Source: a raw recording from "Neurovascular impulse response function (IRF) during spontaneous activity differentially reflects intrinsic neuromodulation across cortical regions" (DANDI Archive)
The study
The authors image the dorsal cortex of awake, head-fixed mice with a wide-field microscope during spontaneous activity, and test whether the coupling between neuronal activity and blood vessels depends on neuromodulators and arousal, and differs across cortical regions.

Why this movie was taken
It is one of many resting-state runs, not chosen for its content; no stimulus. Male Thy1-jRGECO1a mouse, with GRAB-NE. One of two imaged hemispheres, front up, midline at left; single cells are not resolved. Four simultaneous panels of the same field, left to right: neuronal calcium (jRGECO1a dF/F), norepinephrine (GRAB-NE dF/F), total hemoglobin change (blood volume, rises as vessels dilate), deoxyhemoglobin change. Brighter means more; each panel has its own fixed linear grey scale. In the first two panels, vessel outlines or dimming can be artefacts. Clip 0-37.4 s, 188 frames, about 0.2 s apart, each averaging two frames of processed change-from-baseline movies, lightly smoothed; excerpt from the half of the run with most varying pupil size. No motion or bleaching correction was added. Scale not recorded. Separately recorded: whisking was raised at about 0-4.5 s and 27-31.5 s; pupil diameter was largest at 3-4.5 s, smallest near 27-28.5 s, then slightly larger.

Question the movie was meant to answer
How do calcium, norepinephrine and the two hemoglobin signals vary over time and across the cortex, and how do they relate to each other and to arousal?

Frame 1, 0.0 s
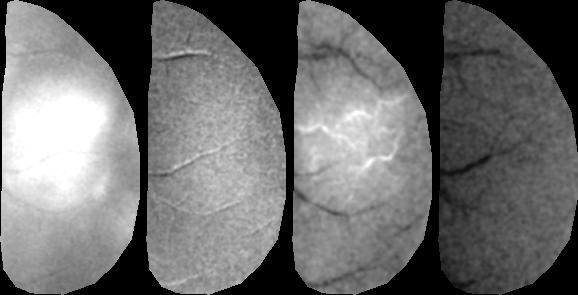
The dorsal cortex of this awake mouse works as a neurovascular unit. Active neurons, reported by jRGECO1a calcium (Thy1 drives expression mainly in excitatory pyramidal cells), signal to arterioles, partly through interneurons and astrocytes. In other work, arterioles dilate about a second later and deliver more oxygen than is consumed, so total hemoglobin rises and deoxyhemoglobin falls. Locus coeruleus axons release norepinephrine across the cortex during arousal; it modulates neurons and can also constrict vessels. The recording asks how these signals covary without a stimulus.

The clip opens in an active, whisking state. Neurons in a broad central territory, probably sensorimotor cortex, are strongly active, with calcium saturating the display there, while frontal and posterior cortex are lower. Norepinephrine is intermediate and fairly even, consistent with diffuse release; its sharp vessel outlines are probably artefact. Branching pial vessels over the active territory stand out with raised hemoglobin, as expected of dilated arteries. Large vessels running to the midline, probably veins draining toward the sagittal sinus, carry reduced deoxyhemoglobin, which suggests that blood flow already outpaces oxygen use. One frame cannot show whether this dilation follows the present calcium activity or an earlier burst.

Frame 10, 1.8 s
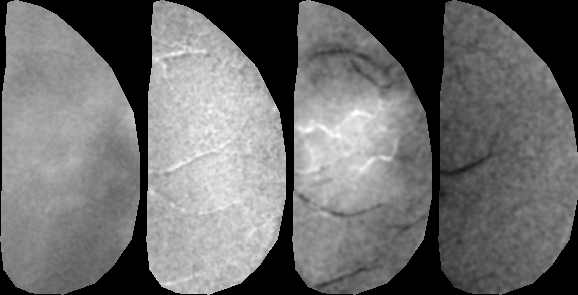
The sensorimotor cortex fires two volleys and then pauses while its vessels stay dilated. Central calcium falls by about a third within 0.4 s, returns almost to its starting level at 1.2-1.4 s, with anterolateral cells peaking slightly earlier, and then halves by 1.8 s, though it stays above baseline everywhere. jRGECO1a takes about 0.4 s to lose half its signal in cortical neurons (PMC4846379), so firing probably stopped more abruptly than calcium shows.

Arterial branches over that territory keep raised hemoglobin throughout. This fits arteriolar dilation outlasting the neurons that recruited it, although dilation was already present at 0 s, so earlier activity must have contributed. From 0.6 to 1.2 s, frontal, lateral and posterolateral cortex and the large anterior vein briefly lose blood while the active territory stays full, perhaps through movement or pressure during whisking.

Deoxyhemoglobin climbs diffusely from its low near 0.6 s, while the main draining vein stays low. The tissue's oxygen surplus is probably shrinking, but well-oxygenated blood is still draining.

Norepinephrine ends broadly higher, consistent with ongoing whisking and arousal. Its sharp peak at 0.8-1.0 s coincides with the transient blood loss and bright vessel outlines, so motion or reduced absorption probably inflates that part.

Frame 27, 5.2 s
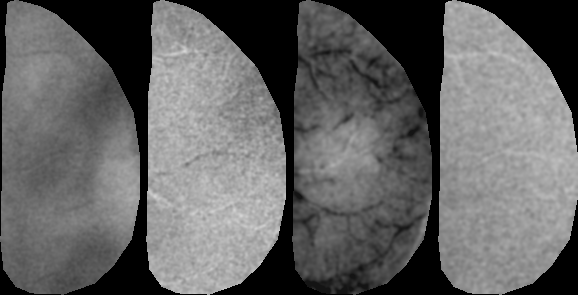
The sensorimotor territory fires again, its vessels briefly empty and then refill, and the surplus of oxygenated blood fades as whisking ends. Central calcium jumps at 2.2 s, so the quiet at 1.8 s was only a pause, and stays high until about 3.8 s; anterolateral, posterolateral and posterior cells join at 2.6-2.8 s. Total hemoglobin first falls across the cortex to a trough at 2.2-2.6 s, central arteries included, then rebounds to a central peak at 3.2 s, with deoxyhemoglobin lowest at 3.4-3.6 s. The rebound trails the volley by about a second, as neurovascular coupling predicts. The trough arrives with the calcium rise and sharp vessel outlines, so movement or pressure may contribute.

By 5.2 s central neurons are quiet while a posterolateral patch, possibly barrel or neighbouring sensory cortex, stays active. Hemoglobin has fallen broadly since 4.6 s, persisting mainly as faint central elevation, while deoxyhemoglobin climbs cortex-wide. Arterioles are probably constricting and inflow dropping, with norepinephrine a possible contributor.

Norepinephrine stays about 3% above baseline throughout, in line with the large pupil. Its jump to 4.5% at 2.4 s coincides with the blood trough, so reduced absorption or motion probably exaggerates it.

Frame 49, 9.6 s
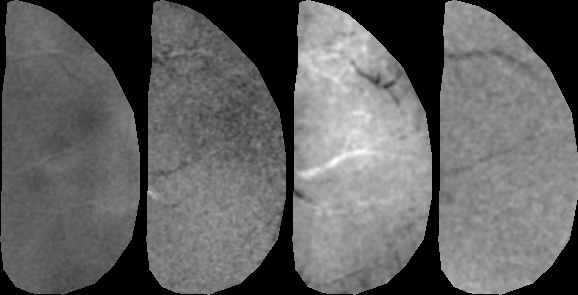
With whisking over, the neurons switch from central volleys to brief peripheral ones, while inflow swings twice across the whole cortex. The low inflow first lets deoxyhemoglobin accumulate to a peak at 5.8 s, when the draining veins stand out with it. Blood volume rebounds from 5.6 s to a peak at 6.4 s, and by 6.4-7.0 s the deoxyhemoglobin is washed out and the veins are low. Central neurons are quiet at this rebound, so release of constriction probably drives it. Hemoglobin then sags to 8.2 s, deoxyhemoglobin rises again, and a second filling peaks at 9.4 s.

Calcium rises in frontal and lateral cortex at 6.6-7.0 s, quiets by 7.4 s, then returns most strongly in frontomedial and lateral patches at 8.4-8.8 s. That volley precedes the second filling by about 0.8 s, but the filling also reaches quiet posterior cortex. A shared arousal-linked or vasomotor drive is therefore probably also involved; in other work, global hemodynamic swings in awake mice follow pupil-linked arousal (PMC4922613).

Norepinephrine falls from about 3% to 1%, especially anterolaterally, plausibly as arousal wanes and the pupil narrows. Less constriction could favor the final dilation, but hemoglobin absorption could also dim the sensor.

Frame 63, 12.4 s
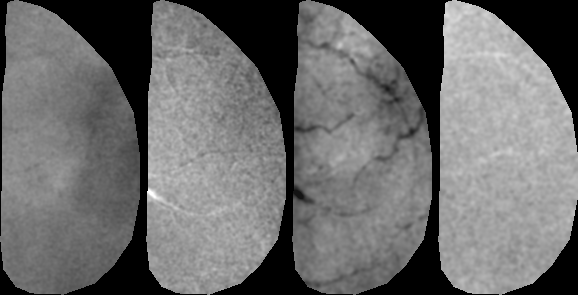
The pial arteries now constrict, and the surplus of oxygenated blood is lost even as peripheral neurons keep firing. After deoxyhemoglobin bottoms out at 10.0 s, arterial branches, tissue and the central midline-draining vein lose blood together from 10.4 s and reach a brief, broad trough at 11.0 s, recovering only partly. Deoxyhemoglobin follows: it rises from 10.6 s, and the central vein turns from low to raised by 11.2-11.4 s. This order fits inflow falling first and less-oxygenated blood then reaching the venous side, rather than veins emptying after arteries.

Calcium patches shift among lateral, posterolateral and frontal cortex, peaking laterally at 12.0 s, before neurons settle to weak, diffuse medial activity at 12.4 s. No matching local dilation appears, so a cortex-wide constricting or withdrawn dilating drive probably outweighs local coupling, though the last volley's response may be pending.

Norepinephrine jumps at 10.6 s, drops, then is higher at 12.4 s. It could promote constriction, but less blood also means less absorption of the sensor's light, so part of these swings is probably optical.

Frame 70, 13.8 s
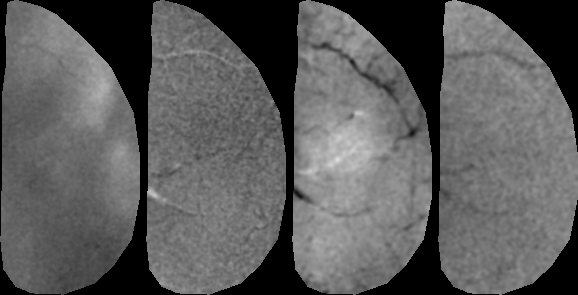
The arterial constriction reverses, and inflow to the central cortex recovers around a new sensorimotor volley. Deoxyhemoglobin peaks at 12.6-12.8 s, when a central vein carries an excess of it, then drops cortex-wide from 13.0 s. By 13.8 s the draining veins are low in it too: fresh blood has reached the venous side.

Central and anterolateral neurons fire together at 13.0-13.2 s, the strongest central activity since whisking ended. Total hemoglobin rises most in the central territory, peaking near 13.4 s as the medial arterial branch regains volume. The shared place suggests coupling, but frontal cortex had begun filling by 12.8 s, before this volley, so release from the preceding constriction probably adds to it. The anterolateral vessel refills at 12.8 s and then empties, and the lateral junction loses blood again at 13.6-13.8 s, so vascular tone is not uniform across the cortex.

Neurons then shift outward: anterolateral calcium rises again from 13.6 s, then a lateral patch at 13.8 s, too recently to judge a vascular response. Norepinephrine is broadly lower by 13.6-13.8 s, compatible with relaxing arterioles, though more hemoglobin would also dim the sensor.

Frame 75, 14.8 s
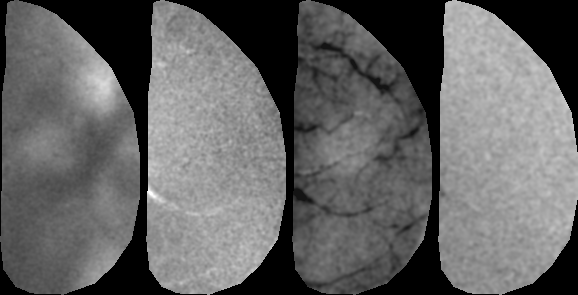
The pial arteries constrict again, so the recovery of the previous second was brief. From 14.0 s the lateral junction, the medial branch and the anterolateral vessel lose blood, and posterior branches join by 14.6 s. Central tissue and its draining vein lose volume in step with them; the centre only looks fuller because it started fuller. Arteries, tissue and veins therefore seem to share one drop in inflow. Deoxyhemoglobin rises almost evenly across the cortex and the low-deoxyhemoglobin veins blend into their surroundings, so oxygen use now outpaces delivery.

Neurons do not explain this. Anterolateral cells fire strongly at 14.0 s and again at 14.8 s, and a small central group becomes active by 14.2-14.6 s. Yet the tissue under the anterolateral patch keeps losing blood through 14.6 s, more than half a second after the first peak, so a widespread constricting drive probably overrides local coupling.

Norepinephrine fluctuates but ends broadly higher, compatible with such a drive. However, blood volume falls at the same time, so reduced absorption probably contributes.

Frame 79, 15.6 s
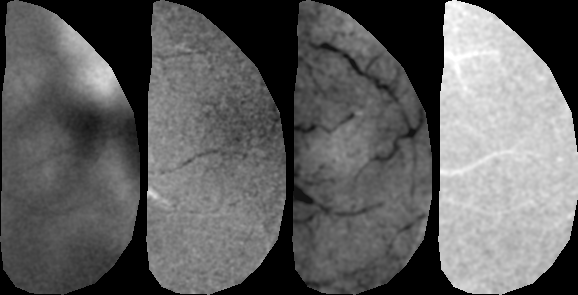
The cortex is now paying for the arterial constriction: tissue keeps consuming oxygen while inflow stays low, so deoxyhemoglobin climbs everywhere. The midline-draining veins, indistinct at 14.8 s, carry raised deoxyhemoglobin from 15.0 s and stand out clearly by 15.2 s, as expected when poorly oxygenated blood reaches the venous side. Total hemoglobin hardly changes: the lateral junction, medial branch and anterolateral vessel stay blood-poor, and the central vein is slightly emptier than at 14.8 s. Its prominence thus reflects poorer oxygenation, not more blood.

Neurons fire in brief, alternating local volleys. Anterolateral calcium collapses by 15.0 s, a lateral patch peaks at 15.2 s, then anterolateral cells fire again by 15.6 s, extending frontally while cells just behind them stay quiet. This could be slow rhythmic activity of lower arousal, but two peaks cannot establish it.

Norepinephrine falls by about half, most clearly anterolaterally, without arterial relief. A lagging constriction remains possible, but absorption by deoxyhemoglobin-rich veins explains the dark vessel lines and may exaggerate the fall.

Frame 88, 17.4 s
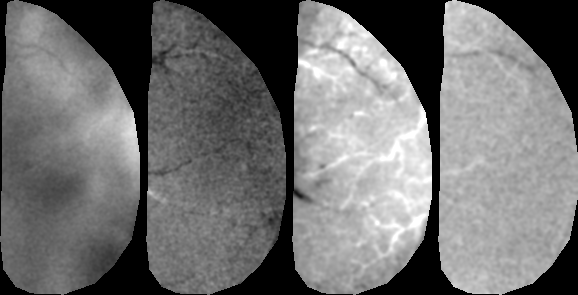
The constriction breaks: arteries refill across most of the cortex and fresh blood begins clearing the accumulated deoxyhemoglobin. The lateral arterial junction stays blood-poor through 16.4 s, and deoxyhemoglobin peaks at 16.6 s. Volume recovers first in posterolateral branches, which creep up from about 16.0 s, then jumps nearly everywhere at 16.8 s and is highest in the lateral tree by 17.2-17.4 s. The anterolateral vessel joins the same jump and ends above baseline, though still darker than the tissue around it. Deoxyhemoglobin falls cortex-wide and the central vein loses much of its contrast, so inflow again exceeds oxygen use.

Neurons may help trigger this. Anterolateral firing fades, lateral cells become active by 16.4 s, posterior, posterolateral and frontomedial groups follow at 16.6-17.0 s, and frontal and lateral cells fire at 17.4 s, too late to have caused it. Coupling could recruit the lateral branches, but such widespread dilation within about a second suggests a shared release of constriction too.

Norepinephrine is lower by 17.4 s. Rising blood absorption would exaggerate this, but much of its anterolateral decline came while vessels were still blood-poor, favoring some real loss of constricting drive.

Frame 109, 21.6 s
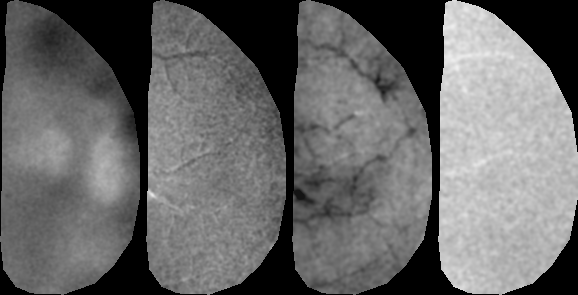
The dilation peaks and ebbs, and a large frontal and lateral volley then draws a local refill before the cortex constricts again. Filling peaks at 17.8 s, with hemoglobin more than 1 uM above baseline over about nine-tenths of the cortex, and the midline-draining veins turn low in deoxyhemoglobin. Arteries, tissue and the central vein then lose volume together, gradually until 19.0 s and sharply at 19.2 s.

Neurons, quiet at 17.8-18.2 s, fire strongly across lateral, frontal and anterolateral cortex at 19.0-19.2 s, with a smaller central-anterior volley at 19.6 s. Frontomedial, anterolateral and central tissue and their arteries refill to a peak at 19.8-20.2 s, as posteromedial vessels lose blood and the central vein again turns low in deoxyhemoglobin. This is the clearest spatial match since the early volleys, so coupling can probably shape flow locally against a constricting background.

The response fades by 20.8 s. By 21.4 s arteries are widely blood-poor and deoxyhemoglobin is climbing, even as posterolateral, then central and lateral patches fire, too recently to judge. Norepinephrine, near baseline at 18 and 20.6 s, rises broadly after 20.8 s, when constriction is already under way; reduced blood absorption probably contributes.

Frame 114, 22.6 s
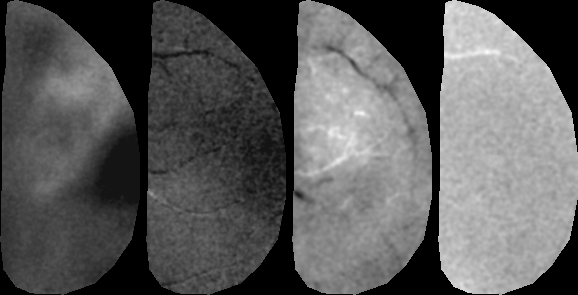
The constriction gives way, longest in the central cortex, while excitation jumps to the front. Blood volume recovers cortex-wide from 21.6 s. Lateral tissue and the lateral artery stop gaining at 22.2 s and slip back, while central small vessels and tissue keep filling, together with the central midline-draining vein, whose raised deoxyhemoglobin fades by 22.4-22.6 s. Fresh blood is therefore probably reaching the venous side. The recovery begins as central neurons fire at 21.6-21.8 s, too early to be their effect, so released constriction probably starts it and coupling may prolong it centrally. Yet a lateral patch, at least as active at 21.6 s, keeps no comparable filling, so regional vascular tone or its neurons' sudden silence may matter. The anterior vein lags, staying rich in deoxyhemoglobin.

Anterolateral neurons fire from 22.0 s, peak at 22.4 s and fade, while lateral calcium drops by 22.0 s and reaches the display floor at 22.6 s. The lateral cells probably enter a silent phase after their volley, as in slow alternating activity.

Norepinephrine falls throughout, most laterally. Central blood absorption cannot easily explain that lateral minimum, but it sits where calcium is lowest, so optical crosstalk is a strong alternative to a real decline.

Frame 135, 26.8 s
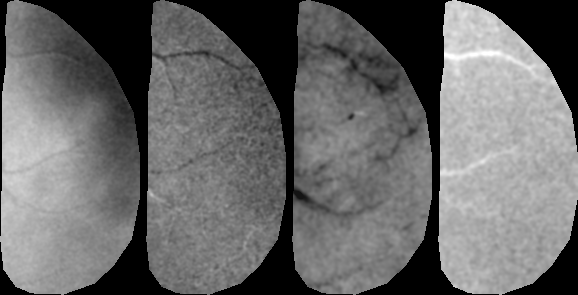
The front of the cortex gets its own brief neurovascular response, then vessels constrict widely before a hemisphere-scale volley. Frontal and anterolateral neurons fire at 23.0-23.2 s. After a momentary dip in blood volume at 23.2 s, frontal tissue, the anterolateral vessel and the anterior vein fill by 23.6-24.0 s, and that vein turns low in deoxyhemoglobin, while the central filling fades. Coupling can explain this place and delay.

By 25.4 s arterial branches are widely depleted despite lateral firing at 24.8-25.4 s. The central draining vein carries clearly raised deoxyhemoglobin from 25.4 s, about half a second after inflow fell.

Frontal and anterolateral neurons fall silent at 26.0 s. Posterior neurons then fire first, at 26.4 s, and medial and central cortex follows strongly at 26.8 s, a spread from back toward centre. This just precedes whisking while the pupil remains near its smallest, so it probably marks the onset of arousal. Central arteries are already less depleted, probably too early to credit this volley.

Norepinephrine stays near baseline, dips laterally at 26.0 s despite blood-poor vessels, then rises broadly by about 1.5% by 26.8 s with calcium. Release is plausible, but the parallel timing leaves crosstalk possible.

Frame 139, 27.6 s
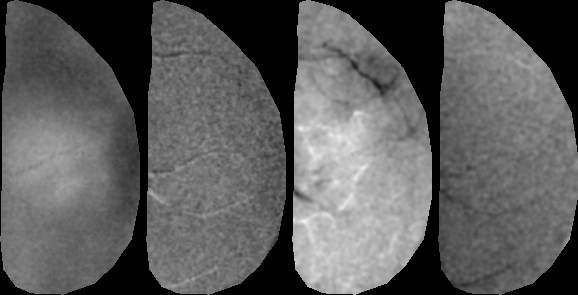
The cortex responds to the medial volley at whisking onset with rapid dilation and washout of deoxygenated blood. Calcium drops at 27.0 s, then central sensorimotor neurons fire a more focal second volley at 27.2-27.4 s that fades by 27.6 s.

Slender central vessels begin filling by 27.2 s. By 27.6 s they, posteromedial branches and surrounding tissue have gained much blood, about 0.8 s after the first volley. This filling reaches posterior cortex, matching the broad first volley better than the second, while anterolateral tissue, whose cells stayed quiet, gains little and remains blood-poor. Coupling is therefore a good candidate. Yet deoxyhemoglobin already falls at 27.0 s, so inflow had probably begun recovering, perhaps through released constriction or an earlier arousal signal. By 27.6 s it is lowest medially and posteriorly, and the central draining vein has lost its excess.

Norepinephrine holds the level it reached at 26.8 s, about 1% above baseline, even as calcium drops and rebounds. That fits modest release at the onset of arousal better than calcium crosstalk alone. Its vessel outlines reverse between frames, probably from motion or blood absorption, so the exact size is uncertain.

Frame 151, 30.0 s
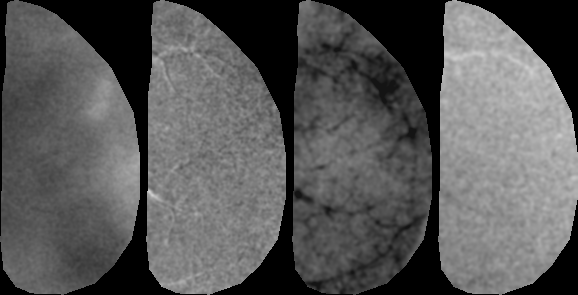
The medial dilation runs its full course, and a broad constriction then ends it while the animal still whisks. Central sensorimotor neurons fire again at 27.8-28.6 s, spreading anterolaterally and laterally before quieting by 29.0 s. Central and posteromedial arteries are fullest at 28.2 s. The posterior ones empty first, while central small vessels and tissue stay full through 28.8 s, so the new volley probably prolongs dilation locally. Deoxyhemoglobin bottoms out at 28.4-28.8 s, most deeply in the midline-draining veins, which clear after the arteries fill.

At 29.0 s blood volume drops sharply across the cortex, and by 30.0 s arteries are depleted nearly everywhere and deoxyhemoglobin is back above baseline. Central firing faded at about the same time, but such a widespread fall suggests active constriction too. The lateral and anterolateral patches firing at 29.8-30.0 s are too recent to have affected flow.

Norepinephrine averages slightly higher from 28.6 s, just before blood volume falls, an order compatible with release preceding constriction. However, the step is about as small as its frame-to-frame fluctuation and coincides with strong calcium, so it is only suggestive; the bright vein outlines are probably blood artefact.

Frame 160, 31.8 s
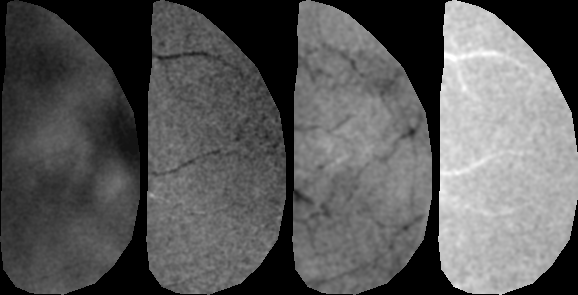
The constriction runs its course and then releases as whisking ends. Inflow stays low at first, so tissue oxygen use lifts deoxyhemoglobin everywhere to a peak at 31.0-31.2 s. The midline-draining veins, barely visible at 30.0 s, stand out from 30.4 s as poorly oxygenated blood reaches them. Arterial and tissue hemoglobin climb together from 31.2 s and deoxyhemoglobin eases by 31.6-31.8 s, though the veins are not yet cleared. The release is broad but partial: by 31.8 s the anterolateral vessel, lateral junction and posteromedial branch have each regained about 1-2 uM and all remain below baseline.

Anterolateral neurons fire again at 30.8-31.0 s and lateral ones at 31.2 s, so coupling may aid the recovery, but its breadth implies shared release of constriction. Far-lateral cells then fall silent as central and posterolateral groups activate, too recently to explain it.

Norepinephrine is highest at 30.2-30.4 s, late in the whisking bout and with the pupil widening slightly, then falls broadly by half by 30.8 s, before refilling. Waning release could relax arterioles, but rising deoxyhemoglobin also absorbs light, explaining the dark vein lines and possibly part of the fall.

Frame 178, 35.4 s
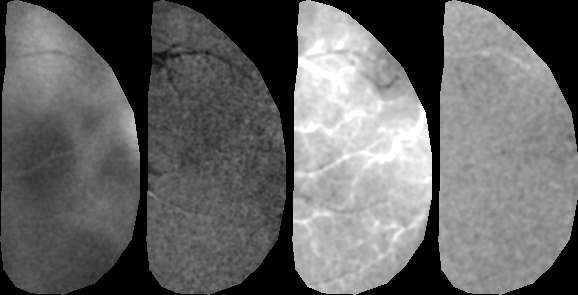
After a last constriction, the cortex dilates as widely as it did near 18 s. The release at 31.8 s proved partial: central tissue filled modestly by 32.4 s after its neurons' activity. Frontal, anterolateral and lateral calcium sank to the display floor at 32.0-32.2 s, probably a silent phase, and returned unevenly. Arteries narrowed again, reaching a sharp low at 33.6 s, deepest at the lateral junction.

Meanwhile lateral, posterior and frontomedial neurons fire broadly from 33.4 to 34.8 s. Lateral and frontomedial vessels begin filling at 34.0-34.4 s, 0.4-0.8 s after the strongest lateral activity; filling spreads everywhere from 35.0 s. By 35.4 s nearly all arteries are engorged and deoxyhemoglobin drops cortex-wide.

That place and delay fit coupling. Yet central arteries also fill although neurons there were only briefly active, so dilation probably spreads along the shared arterial tree or reflects a common release of constriction. Even the anterolateral vessel gains more than 3 uM and rises above baseline.

Norepinephrine falls by 34.2-34.8 s, before most filling and while calcium is high, then does not fall further as blood volume surges. Absorption and calcium crosstalk explain this poorly, making withdrawal of a constricting drive plausible.

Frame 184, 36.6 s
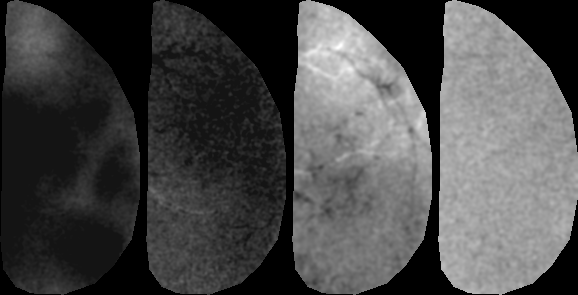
The hemisphere-wide dilation lasts barely half a second at its height before the arteries constrict again. Arteries are still engorged at 35.6 s, narrow from 35.8 s, and lose most of their gain by 36.2 s. The midline-draining veins become lowest in deoxyhemoglobin at 35.8-36.0 s, as the oxygen-rich blood reaches them. By 36.2-36.4 s deoxyhemoglobin is back above baseline and those veins blend in: oxygen use has overtaken inflow.

Central, lateral and posterolateral tissue lose most blood by 36.6 s, including the central territory where neurons were quietest at 35.6 s. Frontal, frontomedial and anterolateral tissue, near cells that kept firing, keep more, and the anterolateral vessel stays above baseline. Local coupling may thus set where dilation survives.

After anterolateral and posterior volleys at 36.2 s and frontal firing at 36.4 s, calcium collapses over most of the cortex within 0.2 s, probably a widespread silent phase. This is faster than jRGECO1a's roughly 0.4 s half-decay (PMC4846379), so signal correction may exaggerate it.

Norepinephrine falls anterolaterally to its lowest here although vessels have constricted, so norepinephrine withdrawal does not reliably accompany dilation. The simultaneous calcium collapse makes crosstalk a possible cause.

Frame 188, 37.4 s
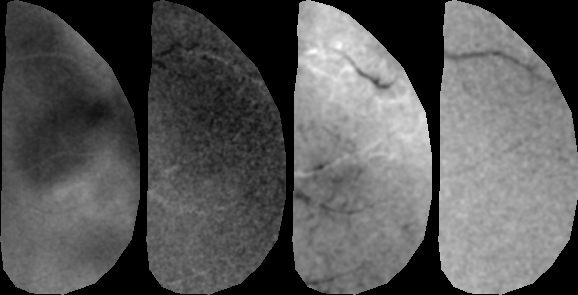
The widespread neuronal silence ends almost at once, and the cortex splits into a dilated front and a constricted back. From 36.8 s calcium returns first laterally and posterolaterally, then over most of the cortex by 37.0 s, peaking posteriorly at 37.2 s. By 37.4 s frontal and central neurons are quiet again while posterior cells stay active. A silence of a few tenths of a second followed by synchronous reactivation resembles the down-to-up switching known from low-arousal cortex.

Frontal and anterolateral tissue and the lateral artery gain blood through 37.0-37.2 s, and the anterior vein fills and turns low in deoxyhemoglobin. This follows the anterolateral and frontal volleys at 36.2-36.4 s by about 0.6-0.8 s, repeating the frontal response near 24 s, so the constriction of 36.6 s was regional. The anterolateral vessel is above baseline too, though darker than the full tissue around it. Posterior vessels remain blood-poor; any response to the newest volley would fall after the clip.

Norepinephrine stays lowest anterolaterally, rising slightly by 37.4 s. Low signal over blood-rich tissue fits weaker constricting drive, but hemoglobin absorption could produce the same pattern.

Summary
Neurons, arterioles and veins form a loop: firing can recruit dilation, inflow washes out deoxyhemoglobin, and constriction lets oxygen use raise it again. During early whisking (0-4.5 s), sensorimotor neurons fired large central volleys, and their vessels were mostly dilated. After whisking, activity became brief, mainly peripheral patches, while arteries repeatedly filled and emptied about every five seconds, with filling near 6.4, 9.4, 17.8, 20 and 23 s and broad depletion near 5.3, 11, 15-16, 21.4 and 25.5 s. Arteries, tissue and veins changed volume almost together; deoxyhemoglobin followed inversely about half a second later. Posterior, then medial firing at 26.4-26.8 s, just before whisking resumed, preceded medial filling at 27.6-28.2 s. Vessels then constricted by 30.0 s while whisking continued. A second hemisphere-wide dilation, as large as that at 17.8 s, came at 35.4 s, after broad firing at 33.4-34.8 s. Calcium collapsed at 36.6 s and returned by 37.0 s, and the clip ended with a blood-rich front and a blood-poor back.

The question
Partly. Calcium varies fastest and most locally; blood volume varies more slowly, combining local responses with broad swings; deoxyhemoglobin changes most evenly, usually opposite to volume. Local filling tends to follow local calcium by 0.6-1.2 s, as at 19.2-19.8, 23.2-24.0 and 26.8-27.6 s. Coupling fails at 14.8 and 25.4 s, when vessels constrict despite firing.

Norepinephrine is diffuse and, over many seconds, follows arousal: about 3.3% above baseline during early whisking and a large pupil, declining to near zero by 22.6-26 s as the pupil narrows, then climbing to about 1.7% at 30.2 s during the second whisking bout (correlation with pupil 0.8 over the clip, much of it from the initial decline). It ends below baseline although the pupil does not shrink further, so the link is imperfect. Its relation to individual vascular events is loose: its fall at 34.2-34.8 s precedes most filling, but 36.6 s breaks the pattern, and its fast swings often mirror blood volume, suggesting absorption. One short run, with possible absorption and crosstalk, cannot establish causes.

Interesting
1. One anterolateral vessel is poorer in hemoglobin than its surroundings for the whole clip, yet it fills and empties with the rest of the cortex. In two other recordings of this mouse it is instead persistently richer. This points to a slow, run-long offset, such as baseline choice, alignment or slowly changing tone, rather than a failure to dilate. The pattern is fairly certain; the cause, and whether it is an artery or a vein, are not. Two-photon diameter and flow measurements across a run would test this.

2. Arteries cycle between filling and depletion about every five seconds, sometimes regardless of local firing. This could be vasomotion, which in awake mouse cortex occurs at 0.05-0.25 Hz, comes in bursts and appears to arise in arterial walls (PMC12361817), or a shared neuromodulatory drive. The swings are clear; a true rhythm is unproven. Longer recordings with spectral analysis, repeated with neuronal silencing or adrenergic blockade, could separate the two.

3. Calcium collapses over most of the cortex at 36.6 s and returns laterally and posterolaterally first, resembling a down-to-up switch at lower arousal; frontal and lateral cortex shows a similar silence at 32.0-32.2 s. Confidence is moderate for the event and low for its identity, since the fall outpaces the indicator's decay and residual hemoglobin correction may contribute. Simultaneous depth electrodes and EEG could test for silent states and whether they shape the following vascular response.

